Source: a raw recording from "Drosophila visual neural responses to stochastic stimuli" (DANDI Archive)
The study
The authors manipulate ion channel expression in single cell types of the fly's motion-detection circuit and ask how the timing of excitatory and inhibitory inputs relates to the speed tuning of motion detection. CT1 is an inhibitory amacrine cell that provides input to the direction-selective T4 cells.

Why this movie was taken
It is one of many recordings of CT1 activity during visual stimulation, in knockdown and control flies. This is a living female Drosophila with RNAi against the calcium channel cacophony in CT1. CT1 carries GCaMP6f, which brightens as calcium rises. Two-photon imaging of the optic lobe (930 nm excitation), one grayscale fluorescence panel. The clip covers 0 to 59.69 s in 195 frames, each averaging 4 raw frames (about 0.31 s), which blurs faster changes. Times assume 13 Hz; the series header says 3 Hz, taken to be an error. It is an excerpt (raw frames 1811-2590 of 11577), not chosen for its content. What was shown during the clip is not stored. Scale and orientation are unknown. Stored frames appear already motion-corrected, so jumps or black margins may be artefacts; uniform flicker or horizontal stripes are probably stray stimulus light. Fixed contrast, 1 px smoothing, no bleaching correction.

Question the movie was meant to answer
How does calcium in CT1 vary over time and place during visual stimulation when cacophony is targeted by RNAi, compared with control flies?

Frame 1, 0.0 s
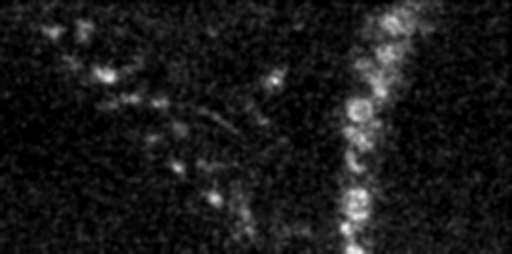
CT1 is a single, huge GABAergic amacrine neuron in each optic lobe. Known anatomy gives it one arbor in medulla layer M10 and another in lobula layer 1 (Lo1), each with one terminal per visual column, joined by long thin neurites (PMC6338461). In other work the terminals behave almost as separate units: lobula ones are excited locally by darkening (PMC8371135), while those in M10 receive ON-pathway input and contact T4 dendrites, helping to set the timing on which T4's direction selectivity depends.

Cacophony is the pore-forming subunit of the fly's main presynaptic voltage-gated calcium channel. Knocking it down should reduce calcium entry when a terminal depolarises, and GCaMP6f reports what calcium signal remains, from this or other sources.

Here the neuron shows a dense, beaded row of rounded, sometimes ring-shaped swellings, probably columnar terminals of one arbor. Across a dim gap lie smaller, sparser spots and thin processes, perhaps the other arbor and connecting neurites. Which is which is not certain: electron microscopy finds larger terminals and tighter columns in Lo1 than in M10 (PMC6338461), which would fit a lobula row. The terminals are already visible, but unequal brightness may reflect indicator, focal depth or resting calcium. One frame cannot separate rest from response, or show how effective the knockdown is.

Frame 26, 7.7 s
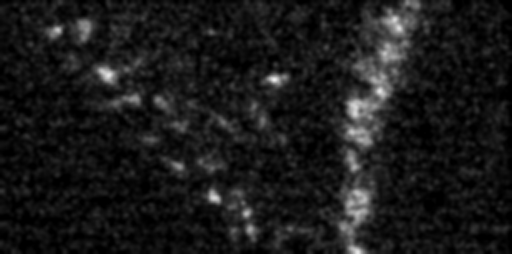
CT1's terminals lose signal together at 3.4 to 4.0 s and stay low for the rest of this interval. The dense row falls by about a quarter by 4.0 s, then recovers to about 13% below its first three seconds. The sparser arbor falls by a similar fraction, and no single column stands apart. The loss is several times the usual change between frames, and the isolated spot in the gap does not share it, so a uniform loss of light or focus explains it poorly. A shared fall in calcium, from an input that ended or from one that inhibits CT1, is the likelier reading.

The slightly brighter terminals at 2.2 to 2.5 s coincide with a flicker of the dark surroundings, probably stray stimulus light, so they are weaker evidence of activity.

The upper ring keeps a dark centre when the frames are considered together, so that terminal probably is hollow; its changing outline from one frame to the next is mostly photon noise.

If the fall is calcium, the terminals had held calcium above their minimum despite the cacophony RNAi. Without stimulus timing or a control, how far the knockdown lowers it stays open.

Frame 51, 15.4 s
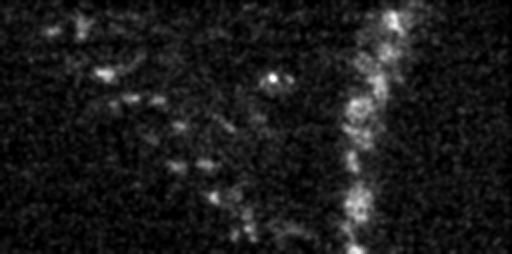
CT1's terminals rise together from about 8.0 s, peak at 8.9 s and then lose the signal in two stages. The dense row gains about a quarter over its level at 7.4 s, including the large lower terminal and the narrow link above it. It drops part-way by 10.2 s, holds an intermediate level until about 13.2 s, then falls to its low level at 13.5 s. The sparser arbor rises by about a sixth and also falls near 13.5 s. The isolated spot in the gap is no brighter on average, although it is an equally fine structure, so a focus change alone is a weak explanation.

The shape resembles a response with a peak and a sustained part: GCaMP6f would decay well within a second after a brief calcium pulse, so five seconds of raised signal would need continuing calcium entry or release. Input reaching many columns at once could do this.

The same terminals and spots persist throughout. Steady fluorescence between responses does not mean that calcium entry is blocked or normal, because GCaMP6f also glows at resting calcium.

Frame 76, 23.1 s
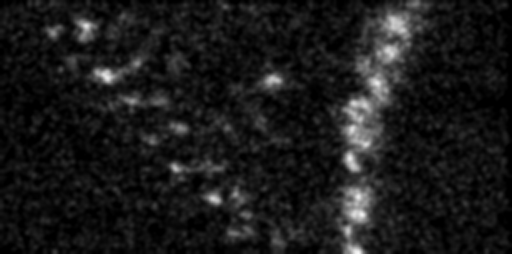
CT1 repeats the shared rise. The dense row, low until about 18 s, climbs to a peak at 18.8 to 19.1 s, roughly a fifth higher, stays partly raised until about 21.5 s and is nearer its low level by 22.5 s. The sparser arbor rises with it. This comes about ten seconds after the rise near 8.3 s, just as the fall at 13.5 s came about ten seconds after the one at 3.6 s. Such spacing suggests a repeating visual stimulus that drives many columns together; CT1's terminals are thought to be well isolated electrically, so widespread input is more likely than spread within the cell.

The isolated spot does not follow the rise, which argues against a general gain in focus. At 23.1 s it is dimmer for one frame, and several fine neurites look fainter or thicker, but changes this brief in structures this dim are within photon noise and need not mean the tissue moved.

No column responds clearly alone. If the rise is calcium, the terminals still respond under cacophony RNAi, though perhaps less than normal.

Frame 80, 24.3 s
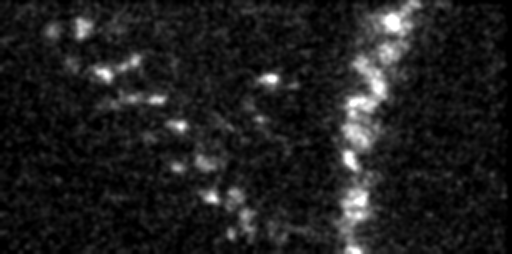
One small part of CT1's dense row brightens alone, and 0.6 s later both arbors join in the largest rise so far. The narrow link above the large lower terminal, slightly weaker at 23.4 s, gains about a third at 23.7 s and more at 24.0 s, while the terminals on either side barely change. At 24.3 s the dense row jumps by about a quarter within one frame, and the sparser arbor by about half, with one of its middle spots nearly doubling. The isolated spot brightens only slightly.

A step this fast suits calcium entry reported by GCaMP6f. The terminals keep their arrangement, the tissue hardly moves within the plane, and the dark surroundings stay dark, so movement or stray light explains it poorly. The link's head start is harder still to explain by a shift of the whole section: known electrical isolation would let one column respond first, before input or a modulatory signal reached the rest.

The rise departs from the roughly ten-second spacing of the earlier ones, so a change in the fly's state is possible as well as a visual event. If calcium, entry or release remains despite the RNAi, through residual cacophony or another source.

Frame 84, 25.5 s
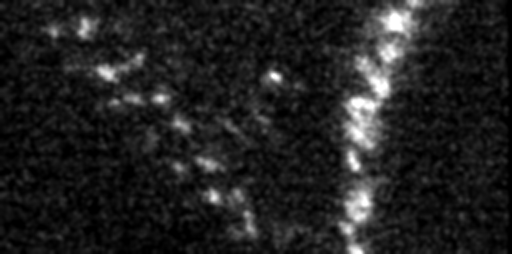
CT1's dense row climbs a little further and holds, about 40% above its level at 23.1 s. The terminals above the ring-shaped pair gain most in the first 0.3 to 0.6 s, and none has fallen back to its earlier level by 25.5 s. Because GCaMP6f decays within a few hundred milliseconds, one brief calcium pulse would not last over a second; calcium must have kept entering or being released if this is a calcium signal.

Across the gap the signal is less sustained. The sparser arbor is brightest at 24.3 to 24.6 s, then loses perhaps a third to a half of its gain by 25.5 s, and the middle spot that had nearly doubled declines most. A transient response on one side and a held one on the other is what isolated compartments with different inputs could do.

The narrow link, which led the rise, stays very bright until 25.2 s and is weaker at 25.5 s, though still above its starting level. It therefore has not ended its response.

Sustained entry would mean that the knockdown leaves some channels working, or that another calcium source contributes.

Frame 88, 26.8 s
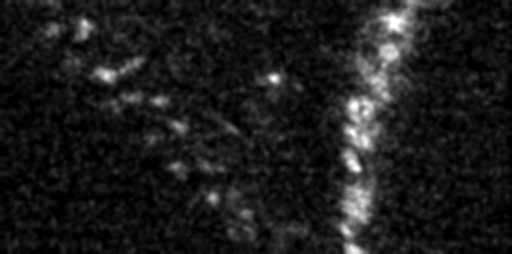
CT1's dense row holds its raised signal until 26.5 s, then nearly every terminal loses part of it in the single step to 26.8 s. Most drop by a tenth to a fifth, the oblique terminal most steeply, and the sparser arbor falls by about a quarter in the same step. The narrow link is the exception: it led the rise and at 26.8 s is still as bright as at 26.5 s. The raised state has lasted about 2.5 s.

A drop shared by both arbors fits the end of a common drive. Once entry stops, pumps and exchangers clear calcium, and GCaMP6f can dim substantially within a few hundred milliseconds. The row nevertheless remains about a fifth above its level before 24.3 s, so calcium probably has not fully returned to rest.

The terminals keep the same arrangement as they dim, and the tissue shifts little within the plane, so the section leaving focus is a weak explanation. The surroundings do not dim either.

A response this large and sustained would mean that cacophony RNAi leaves considerable calcium entry or release in CT1.

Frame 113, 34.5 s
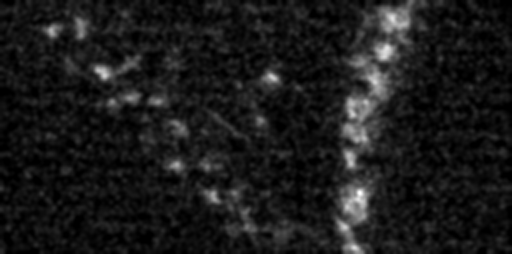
CT1's dense row returns to its earlier level slowly, over about seven seconds, with one small rise on the way. It is about 15% above its level before 24.3 s at 27.1 s, gains roughly a tenth again at 28.6 to 29.2 s, is close to that earlier level by about 31 s, and drops below it at 33.5 s. The large lower terminal follows this course with the rest, so the arbor declines as one. The narrow link, which had outlasted the others at 26.8 s, falls by 27.1 s.

The bump at 28.6 s comes about ten seconds after the rise at 18.5 s, and the drop at 33.5 s about twenty after the fall at 13.5 s. A repeating drive may therefore have continued through the large response and been superimposed on its tail.

Once entry stops, GCaMP6f should dim within about a second, so the slow tail implies calcium entry that tapers, or slow clearance. Focus drift is less likely: the terminals' fine pattern shows no lasting change over these seconds.

Continued modulation shows that responses, if these are calcium, outlast the large event despite cacophony RNAi.

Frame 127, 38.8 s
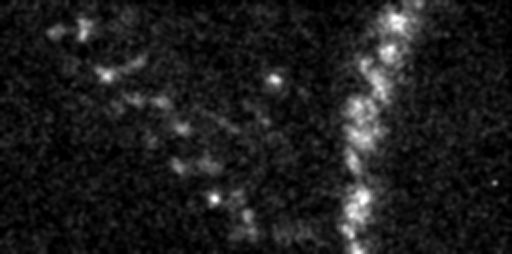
CT1 stays near its lower level until about 38.2 s, then the dense row brightens over two frames, by almost a fifth at 38.8 s. The large lower terminal, the ring-shaped pair, the narrow link and the upper terminals all gain. The link also looks longer and more slanted, but it brightens with its neighbours. The rise spans many columns and the dark surroundings hardly follow, so widespread input driving calcium entry is likely.

Its timing supports this: earlier rises began near 8.3, 18.5 and 28.6 s, so this is the fourth in a series about ten seconds apart. A repeated visual stimulus would explain that better than chance movement would. The large rise at 24.3 s stands outside the series.

Across the gap one spot becomes brighter and more compact at 38.8 s, but its neighbours change little as yet. The two arbors receive different inputs, so they need not rise in the same frame.

The large lower terminal was modestly weaker from 35.1 to 38.2 s, so part of its gain is recovery. If the rise is calcium, some entry or release survives the cacophony RNAi.

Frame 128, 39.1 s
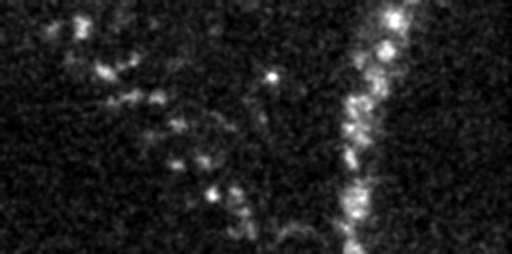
CT1's dense row keeps the signal reached at 38.8 s, and now the sparser arbor joins: most of its spots brighten, by about a fifth together. The two arbors have thus risen within 0.3 s of each other. A drive reaching both would do this, with a small difference in delay or in the brightness of their terminals' responses deciding the order.

The tissue also shifts within the plane, carrying both arbors and the isolated spot the same way by about a tenth of a terminal's width. That is movement, not calcium, but shifts of this size occur throughout the recording without brightening the terminals, so it weakens the case for calcium only slightly. The isolated spot also looks more compact, which leaves room for a small change in depth.

Within the row, the ring-shaped pair resolves into bright points facing the gap, the narrow link is shorter and brighter, and the oblique terminal is unchanged. Such detail in a single frame is largely photon noise.

Some calcium therefore probably remains raised, though this step cannot show how much entry survives cacophony RNAi.

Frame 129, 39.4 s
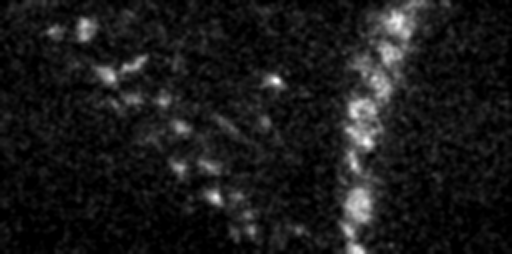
CT1's dense row dims slightly in this 0.3 s step, by about 7%, and the sparser arbor by a little more. The narrow link and the two terminals above the ring-shaped pair lose most, while the pair itself and the large lower terminal change little. A small shared loss is what GCaMP6f would show if calcium began to fall after the rise at 38.5 to 39.1 s, but the step is not much larger than ordinary variation between frames.

The tissue shifts back within the plane by about a tenth of a terminal's width. Fine neurites look different again, the curved one between the lower ends of the arbors shrinking to a spot; it may leave the optical section for a moment.

The compact second terminal from the top becomes dimmer and broader, with a hollow centre, and the bright points of the ring-shaped pair change places. Falling calcium would not reshape a terminal, so these points are unlikely to mark fixed sites of calcium entry; photon noise accounts for most of them.

Lingering calcium remains possible, and the effect of cacophony RNAi cannot be judged from one step.

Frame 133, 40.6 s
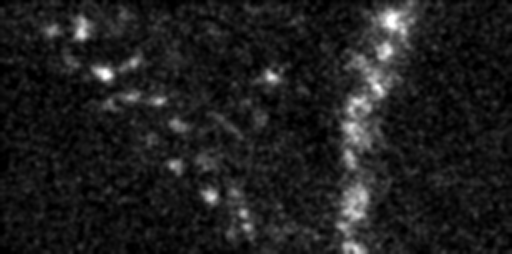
CT1's large lower terminal and ring-shaped pair lose some signal over this 1.2 s, while the row as a whole dips by about a tenth at 40.3 s and half recovers by 40.6 s. The lower terminal goes from evenly bright to dimmer and mottled at 40.3 s, then regains part of its signal; the pair ends weaker and narrower. Falling calcium could do this, but clearance and GCaMP6f decay after one brief pulse should have been well under way by 39.4 s. Some entry probably outlasted the rise.

The other compartments follow no common trend: the uppermost terminal dims by 40.3 s and is bright again at 40.6 s, while an upper spot across the gap brightens. Independent columns could diverge this way.

Both arbors shift slightly together in the last step, and the narrow link changes outline from frame to frame, but the terminals' brightness does not generally follow such shifts. Photon noise and small fluctuations in the drive are at least as likely as movement.

The row has not yet returned to the low level seen before 38.5 s, so the response is better described as partly sustained than finished.

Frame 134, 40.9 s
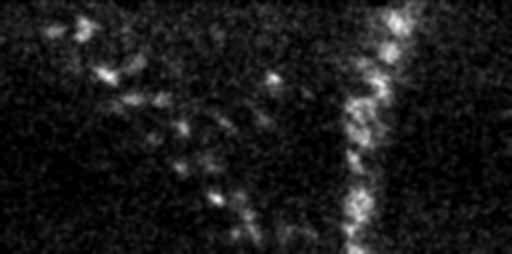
CT1 shows no clear calcium change in this 0.3 s step, although the tissue makes one of its largest shifts of the recording, about a seventh of a terminal's width. Both arbors and the isolated spot move together, yet the dense row's overall signal barely alters. That is useful: movement of this kind does not by itself make the terminals brighten or dim as they did at 38.8 s.

The decline suggested at 40.6 s does not continue. The large lower terminal becomes more compact and ring-like without dimming, and the ring-shaped pair widens again, its upper member regaining some signal as its outline opens. Clearance after calcium entry stops should keep lowering GCaMP6f fluorescence, not redistribute it, so part of the earlier loss was probably noise or a fluctuating drive. The uppermost terminal loses its bright peak while the second becomes more uniform, again without a shared trend.

A faint curved neurite reappears between the lower ends of the arbors, probably by crossing the edge of the optical section.

A small calcium change could still be hidden in this step, which says nothing about cacophony knockdown.

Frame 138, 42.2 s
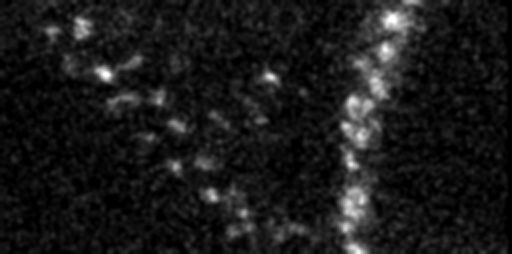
CT1 keeps its intermediate signal over this 1.3 s, with no new shared response. The dense row dips by about a tenth at 41.8 s, in most terminals, and is back at 42.2 s. A one-frame dip and recovery is too brief to read as calcium with confidence.

The ring-shaped pair changes outline most: it forms two hollow shapes at 41.5 s, blurs and dims at 41.8 s, then returns at 42.2 s with brighter lobes and darker gaps between them. Both arbors shift together in that last step, but the pair's fine pattern does not persist from frame to frame, so photon noise contributes much of it.

The dark centre of the upper ring keeps coming back in the same place, as a lasting structure would and noise would not. This terminal may wrap around other neurites of its column, with the centre occupied by unlabelled cells; EM shows CT1 terminals tightly packed with neighbouring columnar axons in the lobula (PMC6338461).

Elsewhere the large lower terminal stays about as bright, and spots across the gap fluctuate independently. Remaining calcium entry under cacophony RNAi stays unresolved here.

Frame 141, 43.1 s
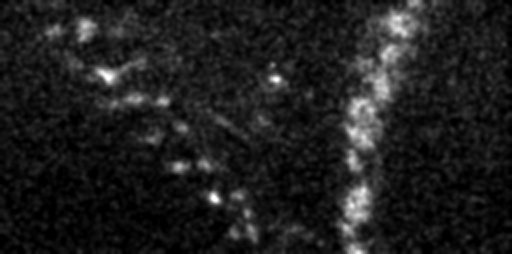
CT1's dense row rises slightly to 42.8 s and loses about a tenth by 43.1 s, led by the uppermost and second terminals. The row thus remains raised, as it has been since 38.8 s, until this last step, where a shared decline may be starting.

One lower spot across the gap brightens from 42.5 s and looks most compact at 43.1 s, although its total signal is already declining by then. That could be calcium entering a single terminal. The dark surroundings brighten briefly at 43.1 s, probably from stray light, so part of the sharp look of that frame is not calcium. The isolated spot is also brightest at 42.8 s, but only for one frame.

The long oblique neurite seems to appear, shrink and return within 0.6 s, too fast for growth or retraction; its total signal hardly changes, so this is mostly photon noise in a dim structure.

The upper member of the ring-shaped pair closes into a fuller ring and keeps its dark centre at 43.1 s, supporting a truly hollow terminal. How much calcium entry remains under cacophony RNAi stays unresolved.

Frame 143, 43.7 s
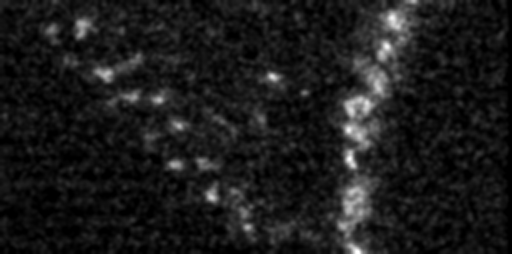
CT1's dense row is slightly lower than at 42.8 s and shows no shared rise over this 0.6 s. The uppermost terminal loses most between 43.1 and 43.4 s, the narrow link gains a little, and the other terminals stay within ordinary variation. A gentle decline from the raised state is possible, but not yet clear.

Across the gap, the lower spot that was compact at 43.1 s weakens by 43.4 s and is dimmer at 43.7 s, and the branched spot higher in the same arbor loses about a quarter. The fall is fast enough to be calcium clearance and GCaMP6f decay after a brief response. Some of the first step is simply the loss of stray light that had lifted the whole field at 43.1 s. The isolated spot also dims a little, within its usual variation.

The ring-shaped pair blurs into one mottled mass at 43.4 s, then separates at 43.7 s into a sharp upper ring with a dark centre and a compact lower member. The ring's return in the same place further supports a hollow terminal, but calcium entry remaining under cacophony RNAi is still unresolved.

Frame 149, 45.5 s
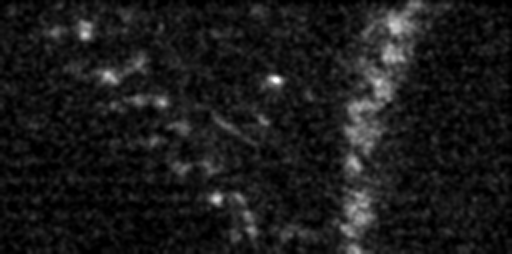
CT1's dense row loses signal steadily over these 1.8 s, about 14% overall, ending the state it had held since 38.8 s. The fall is deepest in the ring-shaped pair, whose upper member loses about 30%, and is clear in the narrow link and the large lower terminal, while the two uppermost terminals hardly change. The timing again fits the earlier falls near 13.5 and 33.5 s, so a repeating drive has probably ended, and calcium is being cleared.

The sparser arbor barely falls. That the two arbors, and the ends of the row, differ suits isolated compartments with their own inputs, though unequal depth across the section could contribute.

As the pair dims, its upper ring goes from blurred to an open hook at 45.5 s and the lower member spreads. Fewer photons make such outlines less certain, so this need not be remodelling or a change of focus. The isolated spot stays within its usual range while both arbors shift slightly.

Across the gap, a lower spot brightens at 44.6 s and fades by 44.9 s. One bright frame cannot establish calcium entry surviving the cacophony RNAi.

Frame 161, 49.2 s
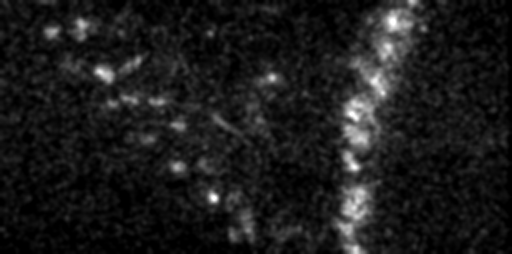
CT1's dense row rises again from 48.9 s, after about three seconds at its lowest level since the start of the decline. By 49.2 s it is about a fifth above its level at 48.6 s, and the upper ring, the narrow link and the large lower terminal gain most. The uppermost terminals gain less. The dark surroundings stay close to their usual level, so widespread visual input opening remaining calcium channels in many columns is likely.

Two things favour calcium over movement. The terminals shift by only a fraction of their width and keep the same layout as when they were dim. The rise also comes about ten seconds after the one at 38.5 s, continuing the series at 8.3, 18.5 and 28.6 s.

Across the gap the lower spot gains, but the branched one and the sparser arbor as a whole have not yet clearly changed. The isolated spot dims in the last frame, within its usual variation.

If the rise is calcium, entry or release is not abolished by cacophony RNAi; whether it is reduced needs a control.

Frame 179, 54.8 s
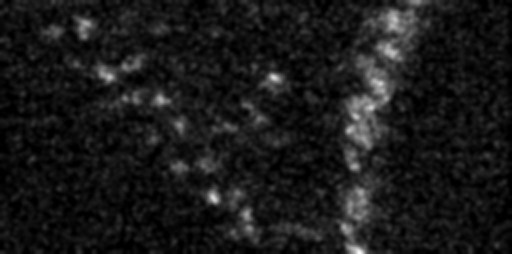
CT1's dense row keeps rising after 49.2 s, reaches its peak at 50.2 to 50.8 s, about a third above the level of 48.6 s, and stays partly raised until about 53.8 s. Then it drops by roughly a fifth within 0.7 s and is at its low level by 54.5 s. The ring-shaped pair, the narrow link and the large lower terminal all share this course. The sparser arbor, also raised until about 53.8 s, falls by almost as large a fraction at the same time.

The response therefore has a rise, a peak, a lower plateau and an abrupt end, spanning about five seconds. GCaMP6f's faster decay means calcium entry or release must have continued through the plateau and then stopped together in both arbors, as prolonged, widespread visual input could produce. Residual cacophony or another source could supply it.

The terminals keep the same positions and layout at the peak and after the drop, which favours calcium over focus. The isolated spot does not take part and is even brighter briefly at 53.2 s.

Fine neurites change outline as the terminals dim, but they are too faint for this to show a slow drift.

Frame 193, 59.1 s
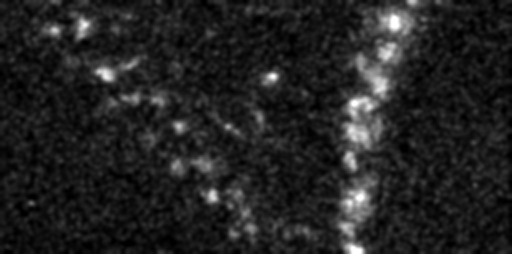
CT1's dense row brightens together again in the last step, after about four seconds at a low level. Between 58.5 and 59.1 s the uppermost terminal, the ring-shaped pair, the oblique terminal, the narrow link and the large lower terminal all gain, the row by about an eighth, and the sparser arbor rises too. The dark surroundings brighten at 58.8 to 59.1 s, probably from stray stimulus light, but the terminals gain more than this background does, so shared calcium entry remains possible.

The timing is the stronger evidence. Rises near 8.3, 18.5, 28.6, 38.5, 48.9 and now 59 s, and falls near 3.6, 13.5, 33.5, 43.7 and 54.2 s, form a cycle of about ten seconds, roughly half raised and half low. The isolated spot, the surroundings and the tissue's movement show no such cycle. A repeated, widespread visual stimulus probably drives it, although the larger rise at 24.3 s falls outside the series and needs another cause, such as a change in the fly's state.

If this is calcium, the terminals still respond under cacophony RNAi; whether more weakly than normal needs controls. One frame cannot show its decay.

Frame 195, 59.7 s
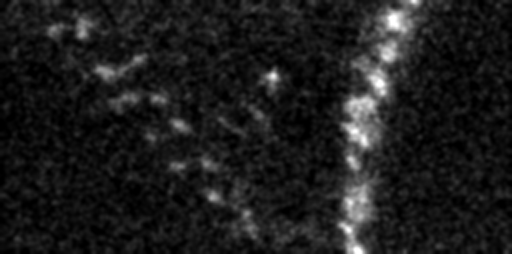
CT1's dense row goes on brightening to the end of the excerpt, about a quarter above its level at 58.5 s by 59.7 s. The uppermost terminal, the oblique one, the ring-shaped pair and the large lower terminal all contribute, and the narrow link keeps its gain. The dark surroundings have returned to their usual level, so the gain is not stray light. A signal that builds over about a second implies continuing calcium entry or release, as in the rise that began near 48.9 s, and the excerpt ends before any decay.

Across the gap, the branched and upper spots weaken after 59.1 s, so the sparser arbor does not follow this last rise. Isolated compartments with different inputs could diverge this way. The upper ring's outline changes at each frame, within photon noise.

Overall, the minute shows shared rises about ten seconds apart, one larger response from 24.3 s, and one terminal-sized element, the narrow link, that led it by 0.6 s. Calcium signalling in CT1 therefore probably survives cacophony RNAi; whether it is reduced requires stimulus timing and matched controls.

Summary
CT1 is one giant GABAergic amacrine neuron per optic lobe, with one terminal per column in medulla layer M10 and in lobula layer 1 (PMC6338461). In other work these act as nearly independent units, and those in M10 inhibit T4 dendrites. Cacophony RNAi should reduce calcium entry when they depolarise.

Here a dense row of terminals lies across a gap from a sparser arbor. Which is M10 is uncertain: larger terminals and tighter columns are known from the lobula. The row was visible throughout, as GCaMP6f at resting calcium would allow. It rose and fell by about a fifth in a cycle of about ten seconds, rising near 8.3, 18.5, 28.6, 38.5, 48.9 and 59 s and falling near 3.6, 13.5, 33.5, 43.7 and 54.2 s. A larger response began in the narrow link at 23.7 s, reached both arbors at 24.3 s, held the row about 40% up until 26.5 s, fell partly at 26.8 s and faded over several seconds. Single-frame changes of outline are mostly photon noise. Small movements occur throughout, but brightness does not follow them.

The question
This movie answers the question well for time, partly for place, and not for the effect of knockdown. The cycle and the 24.3 s response are shared by many columns and, less strongly, by the sparser arbor. The isolated spot, background and movement do not show the cycle, and the terminals keep their layout when bright, so calcium is likelier than focus. The one clear local difference is the link's 0.6 s lead. RNAi therefore probably did not abolish CT1's calcium signals. Among the other flies examined, a ten-second cycle was found in two controls and one further knockdown, about 31, 7 and 11% from trough to peak against 19% here; one control and one knockdown had none. A control also gave sudden rises of about 45%, like that at 24.3 s. These ranges overlap, and the arbor and stimulus of each clip are unknown, so reduction by RNAi is neither shown nor excluded.

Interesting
The ten-second cycle, raised for about five seconds and low for about five, is probably a repeated stimulus. Confidence is high that it is real, since other flies share the period, and moderate that it is visual, because stimulus onset is not stored. Averaging the full recording by onset would test it.

The 24.3 s response lies outside the cycle. It may reflect a change in the fly's state, a modulator or an unusual stimulus. Confidence is moderate that it is calcium, low for the cause. Recording movement of the fly, with a calcium-insensitive red marker, would help.

The upper ring-shaped terminal stays hollow in the average of every part of the movie. CT1 may wrap around other columnar neurites. Confidence is high for the shape, low for the wrapping. Electron microscopy or a membrane marker with labelled columnar partners could show it.

